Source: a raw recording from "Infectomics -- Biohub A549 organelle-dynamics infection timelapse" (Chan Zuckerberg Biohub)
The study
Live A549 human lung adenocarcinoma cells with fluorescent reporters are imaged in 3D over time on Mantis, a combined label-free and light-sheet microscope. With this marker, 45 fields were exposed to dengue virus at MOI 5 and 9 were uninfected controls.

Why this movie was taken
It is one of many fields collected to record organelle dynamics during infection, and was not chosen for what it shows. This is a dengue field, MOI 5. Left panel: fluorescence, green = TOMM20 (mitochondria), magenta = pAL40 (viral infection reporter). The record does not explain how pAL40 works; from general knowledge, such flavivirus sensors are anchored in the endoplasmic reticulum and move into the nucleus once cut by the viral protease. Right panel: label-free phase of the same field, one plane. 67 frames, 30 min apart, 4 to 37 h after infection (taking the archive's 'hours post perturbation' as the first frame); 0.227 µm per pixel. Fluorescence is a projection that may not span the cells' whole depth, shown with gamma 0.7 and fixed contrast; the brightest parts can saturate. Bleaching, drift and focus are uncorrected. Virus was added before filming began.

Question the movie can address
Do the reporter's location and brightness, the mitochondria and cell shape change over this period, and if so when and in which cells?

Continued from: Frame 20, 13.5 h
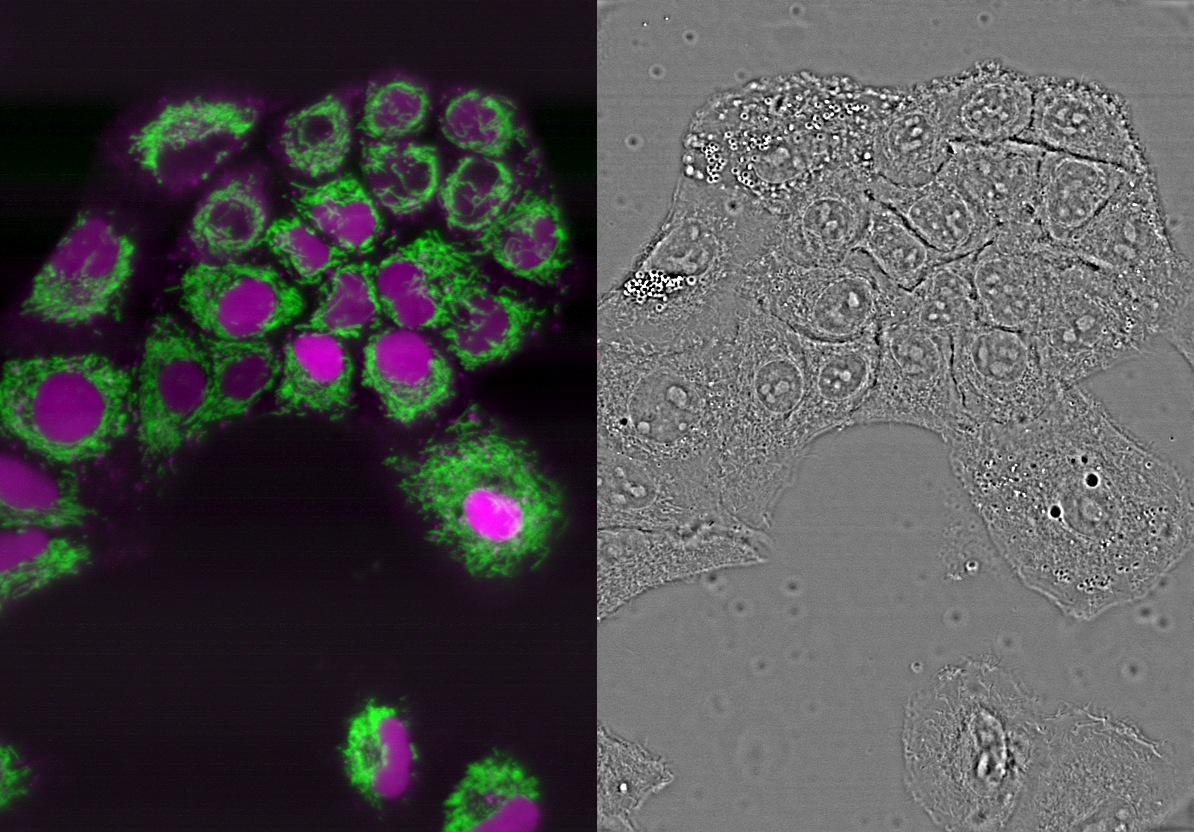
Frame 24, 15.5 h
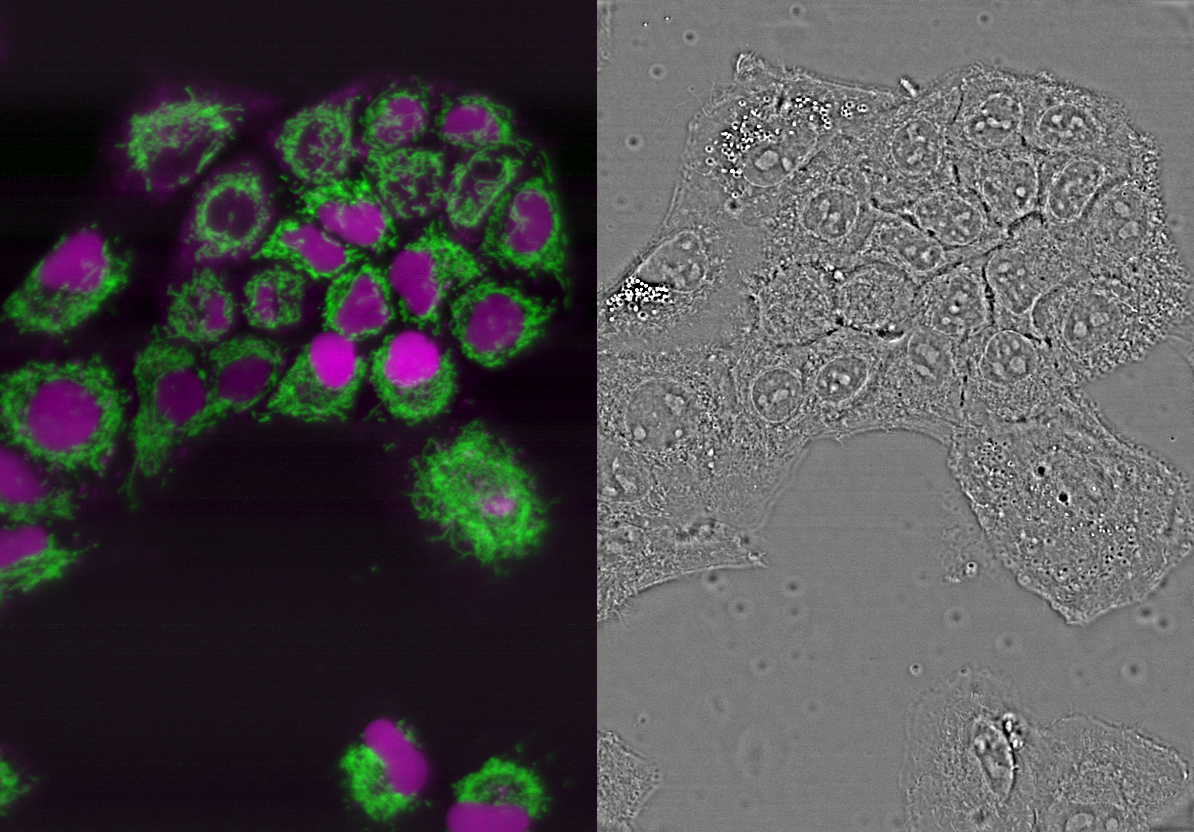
The vesicle-rich cell's nucleus is sinking or rising out of the imaged depth. Its pAL40 stays bright at 14.0 h, then shrinks to a dim patch by 15.5 h as mitochondria cover it, and the reporter captured from the whole cell falls by about two-thirds. Rupture would spill reporter into the cytoplasm, but the cytoplasm stays dark, and phase still outlines the nucleus and its nucleolus at 15.0 h. Export or degradation within an hour is possible but less likely. Depth therefore matters when reading this cell's brightness, although the earlier loss of its cytoplasmic haze still supports release.

The two brightest island nuclei give a case less dependent on depth. The lagging one has caught up, and both are smooth ovals displaced toward the island's interior, with thread-like mitochondria massed opposite. An expanding perinuclear ER or replication compartment could push them aside, but ordinary nuclear positioning would look similar.

An interior cell with clear nuclear pAL40 rounded by 15.0 h and became two daughters by 15.5 h. Their dim, patchy centres fit soluble reporter dispersing at nuclear envelope breakdown and awaiting re-import, although rounding also changes the imaged depth. Reporter-positive cells can therefore still divide.

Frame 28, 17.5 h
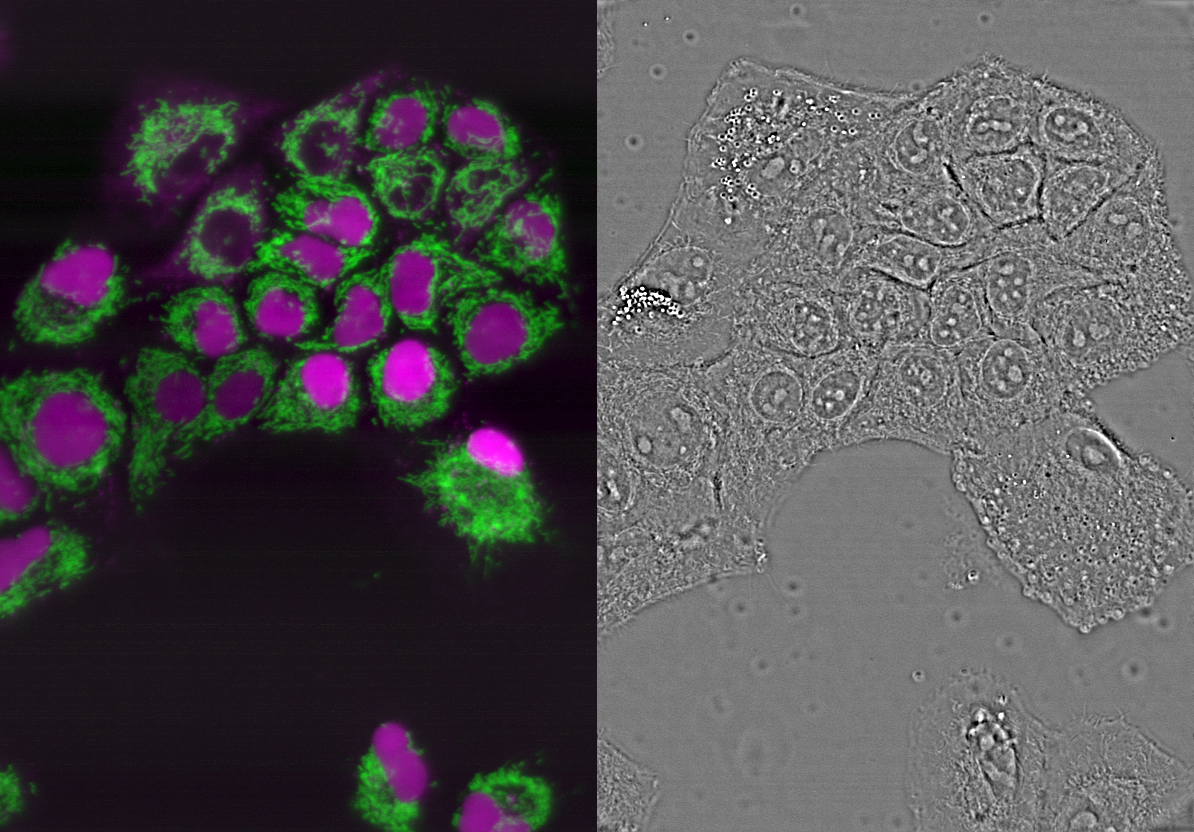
The vesicle-rich cell kept its nuclear pAL40 after all. The signal vanished under mitochondria at 16.0 h, glimmered at 16.5 h, then returned near saturation by 17.0-17.5 h as the nucleus, distinct in phase, came to lie against the margin facing the island. Such rapid recovery fits nuclear movement in and out of the imaged depth and argues against export or degradation. Dynein or actomyosin may drive the movement, and a crowded, vesicle-filled cytoplasm may push. Marginal blebs have returned, but the mitochondria remain thread-like, so death is not evident.

The 15.5 h daughters filled their nuclei with pAL40 over 16.0-16.5 h and then changed little, supporting re-import of soluble reporter rather than fresh cleavage.

The two brightest island nuclei stay strong but sit more centrally, with mitochondria surrounding them more evenly, which weakens the idea of a growing replication compartment pushing them aside. Several neighbours remain dim, so the response is still uneven; no new division is evident.

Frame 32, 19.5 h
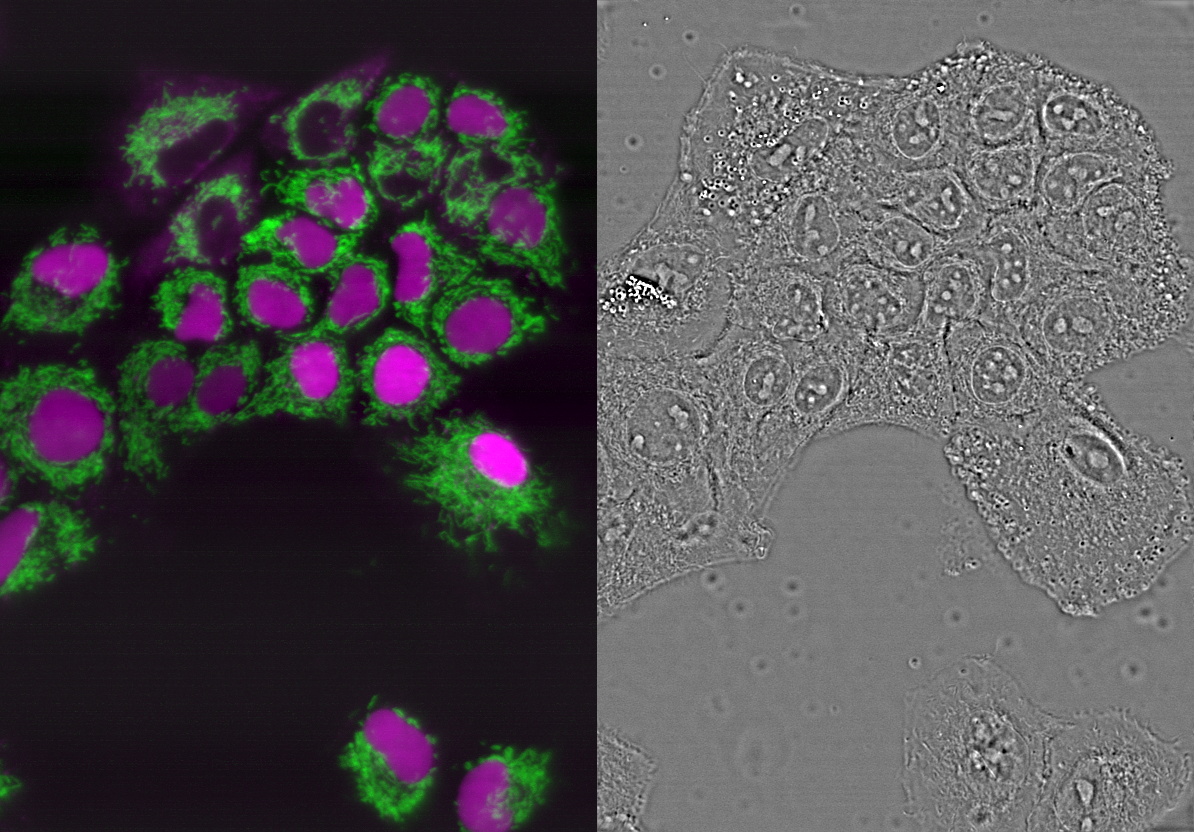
The culture has entered a quieter phase: no cell rounds up or divides, and the nuclear pAL40 pattern holds instead of spreading. The two brightest island nuclei remain strong without a sustained climb, perhaps because cleavage and import now balance loss. They looked brighter at 18.0-18.5 h, but TOMM20 and uninfected cells brightened at the same moment, so part of that pulse is in the imaging. The granular cell and its two neighbours keep dark nuclei and faint cytoplasmic haze. They may be uninfected, not yet making protease, or poor reporter expressers.

The vesicle-rich cell's nucleus stays near saturation as it moves inward from the margin, and thread-like mitochondria extend around it. Its continued brightness fits repositioning without reporter loss, and many of its vesicles now lie nearer the rim.

One isolated sister's lobed nucleus broadens into a smoother oval by 18.5 h while its dense refractile body loosens into granules, suggesting relief of local compression. Several island nuclei are instead notched, probably by neighbouring organelles; this need not be viral. Mitochondria show no general fragmentation.

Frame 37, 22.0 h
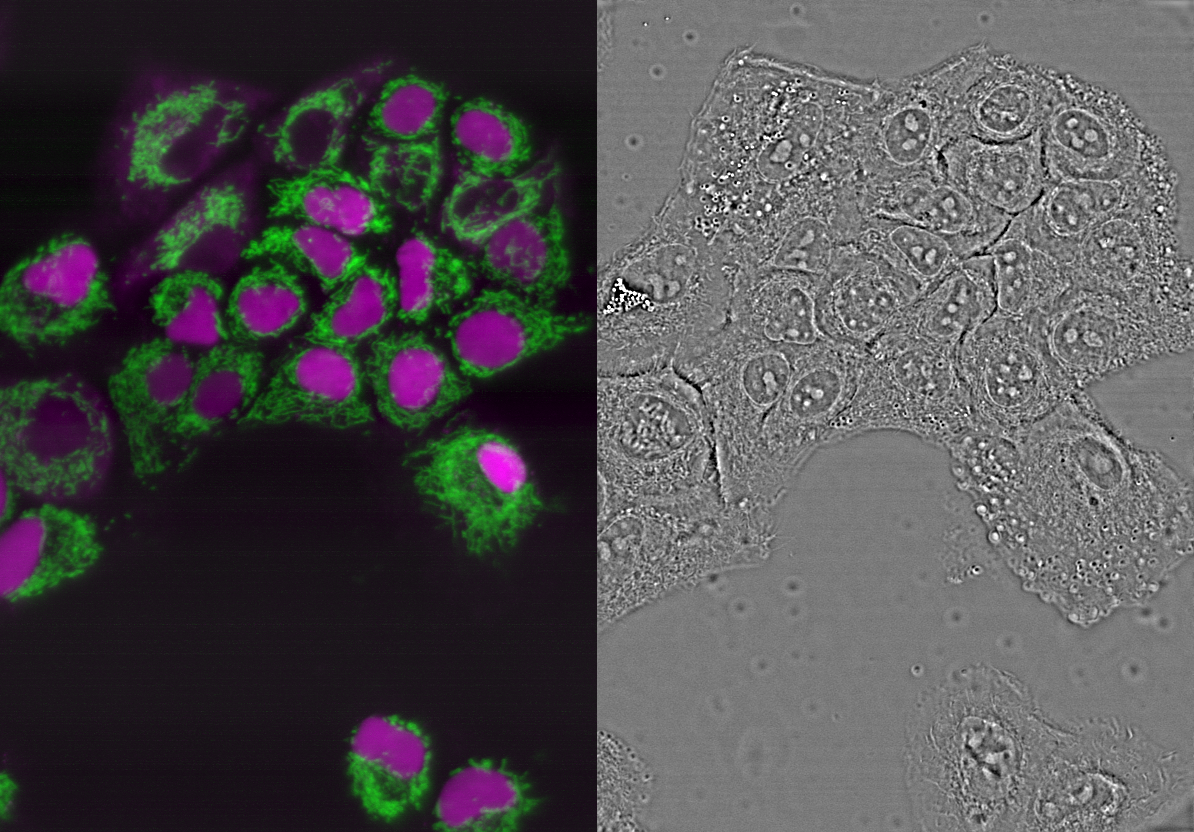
A large, reporter-positive cell at the island's left side is probably entering mitosis. Its nuclear pAL40 held until 21.5 h, then fell abruptly by 22.0 h to a dim centre with faint haze through the cytoplasm. At the same moment its nucleus turned coarsely textured in phase, as if chromatin were condensing, and clefts opened along its borders. Nuclear envelope permeabilisation releasing soluble reporter fits best; movement out of the imaged depth would not explain the chromatin change. Rounding and division should follow, with re-import into the daughters.

The two brightest island nuclei have lost a quarter to a third of their pAL40 since 19.5 h, most clearly the right-hand one, while their thread-like mitochondria persist. Uninfected fields dim by only a few per cent over these hours and other positive nuclei here hold steady, so the loss is largely specific to this pair. Reporter turnover, dilution or a depth change could contribute, and their protease activity is not visibly rising. The vesicle-rich cell keeps its bright nucleus, but rounded vacuoles or blebs have enlarged along one margin. Clefts also outline a reporter-dark interior cell, suggesting contraction or thickening at its junctions, without rounding so far.

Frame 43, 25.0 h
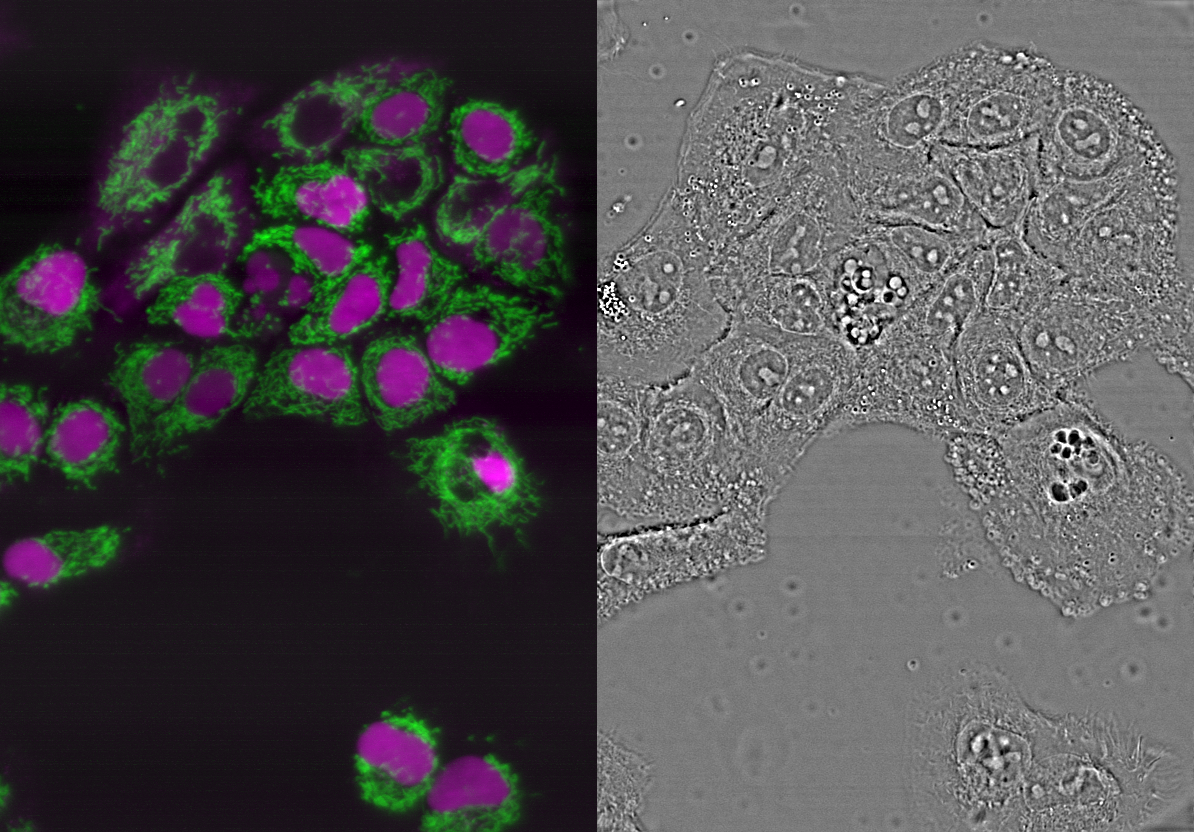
An interior island cell dies, the first clear death here. Its nuclear pAL40 was intact at 24.0 h, though its mitochondria had already drawn into a tight ring from 23.0 h. By 24.5 h the nucleus and mitochondria had collapsed inward, and by 25.0 h the cell was a cluster of rounded bodies, several holding dim pAL40, with most TOMM20 signal gone. This rapid fragmentation fits caspase-driven apoptosis. Infection may have triggered it, but the cell was not among the brightest reporters, and brighter neighbours keep thread-like mitochondria.

The large left-hand cell divided as predicted: it was furrowing at 22.5 h, and its daughters' nuclei had refilled with pAL40 by 23.0 h, supporting fast re-import. A cell below it rounded at 23.5 h, and a daughter-like cell regained nuclear reporter over 24.0-24.5 h.

In the vesicle-rich cell, vacuoles appear beside the nucleus at 23.0-23.5 h and multiply, displacing mitochondria and probably compressing or covering the still-bright nucleus. Swollen endosomes or ER are possible sources.

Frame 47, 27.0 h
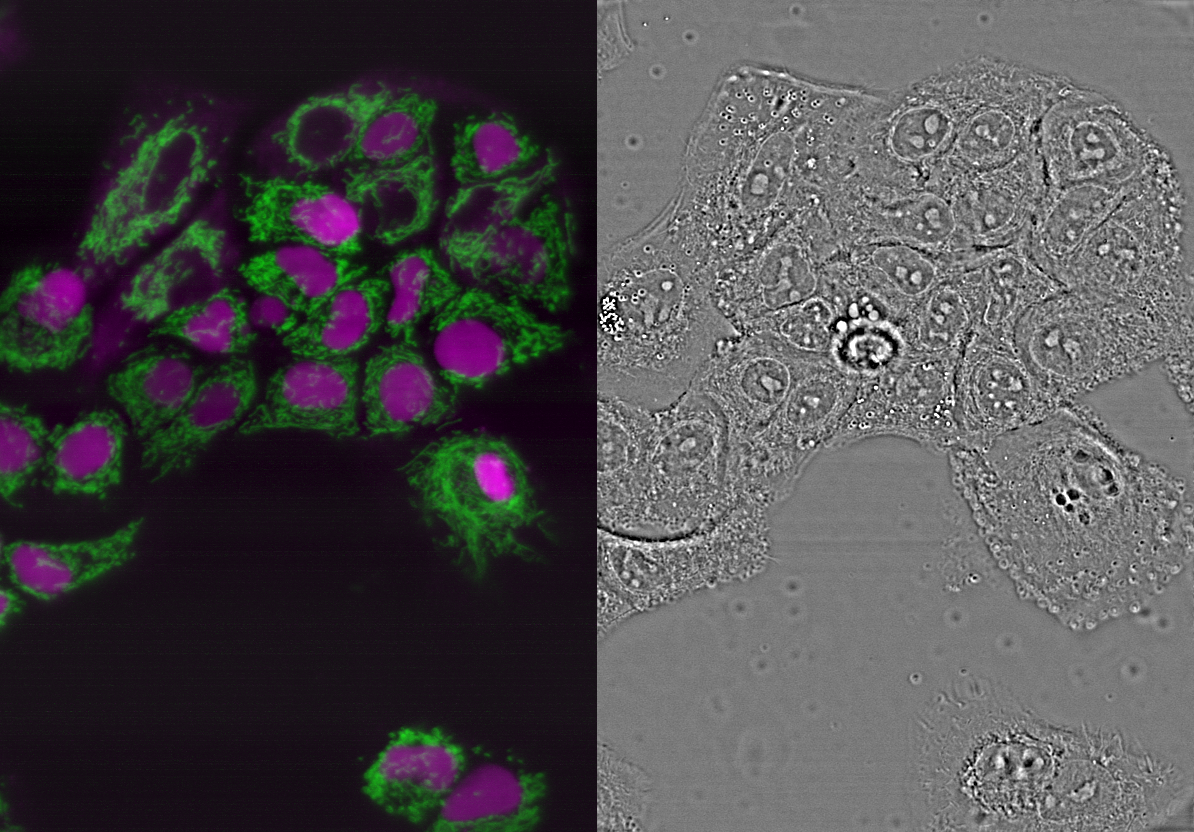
The island is clearing its apoptotic cell without losing its cohesion. The cell's cluster of rounded bodies tightens by 25.5 h, then becomes one dense, ringed remnant with a few attached blebs at 26.0 h. Its dim pAL40 shrinks into a small mass, TOMM20 is gone, and neighbours close around it with their thread-like mitochondria intact. This fits apical extrusion, in which neighbours' actomyosin squeezes a dying cell out, although engulfment is possible. No neighbour has followed it into death, and no new division is visible.

The vesicle-rich cell is recovering from its vacuolation: its vacuoles shrink after 25.5 h, mitochondria refill the space and its bright nucleus relaxes into a longer oval by 27.0 h. Compression or covering therefore explains the earlier small patch better than reporter loss. As it recovers, one isolated sister starts to gather small vacuoles around its nucleus by 27.0 h.

Most nuclei look dimmer from 26.5 h, but TOMM20 falls with pAL40 and uninfected fields dim too, so much of this is an imaging change rather than reporter loss. Mitochondrial threads increasingly overlie several island nuclei and hide more of the signal. Dark nuclei remain dark, so reporter release is not visibly spreading.

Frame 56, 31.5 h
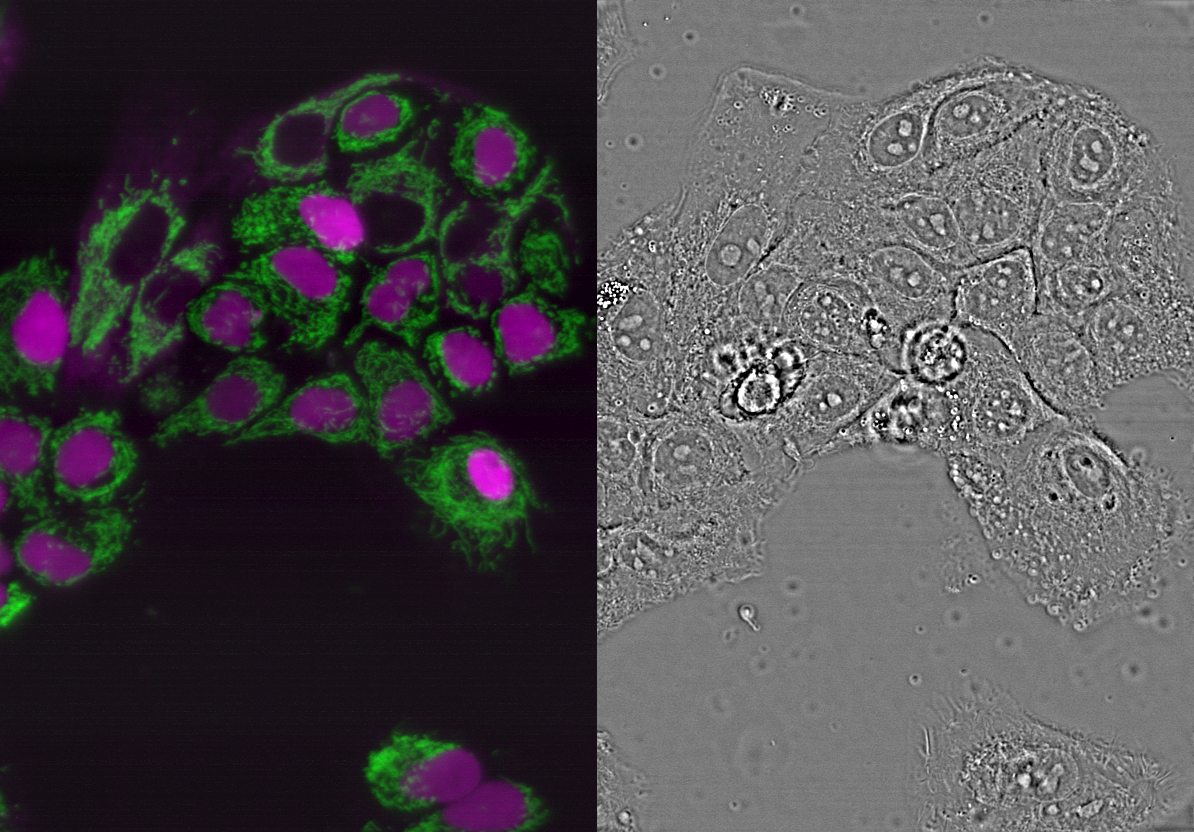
Death is no longer a single event: two more island cells fragment, both close to the first remnant. An interior cell beside it shows a shrinking nucleus and disordered mitochondria at 28.0 h, then collapses into blebs by 28.5 h. One of the dim lower-left pair is intact at 29.0 h, blebs at 29.5 h and is a cluster of rounded bodies by 30.0 h, with nuclear pAL40 gone and only faint TOMM20 haze left. The speed and blebbing suggest apoptosis. The first had been among the brighter island nuclei and the second among the dimmest positive ones, so reporter level does not predict death here. Late infection, signals from dying neighbours, or imaging stress could contribute.

One isolated sister vacuolates and recovers. Vacuoles ring its reporter-positive nucleus at 27.5 h, swell through 29.5 h and have largely gone by 30.5-31.0 h, when nuclear pAL40 is smooth again. Such quick reversal fits fluid-filled compartments, perhaps swollen endosomes, more than terminal injury.

The large reporter-positive cell at the right margin is rounded at 28.0 h, two daughters by 28.5 h, and their nuclei refill with pAL40 by 29.0 h, again consistent with rapid re-import. At the left margin, a granular cell's positive nucleus returns by 28.5 h to its level of 25 h as overlying mitochondria clear, so covering explains the change better than new cleavage. Several island nuclei stay dark.

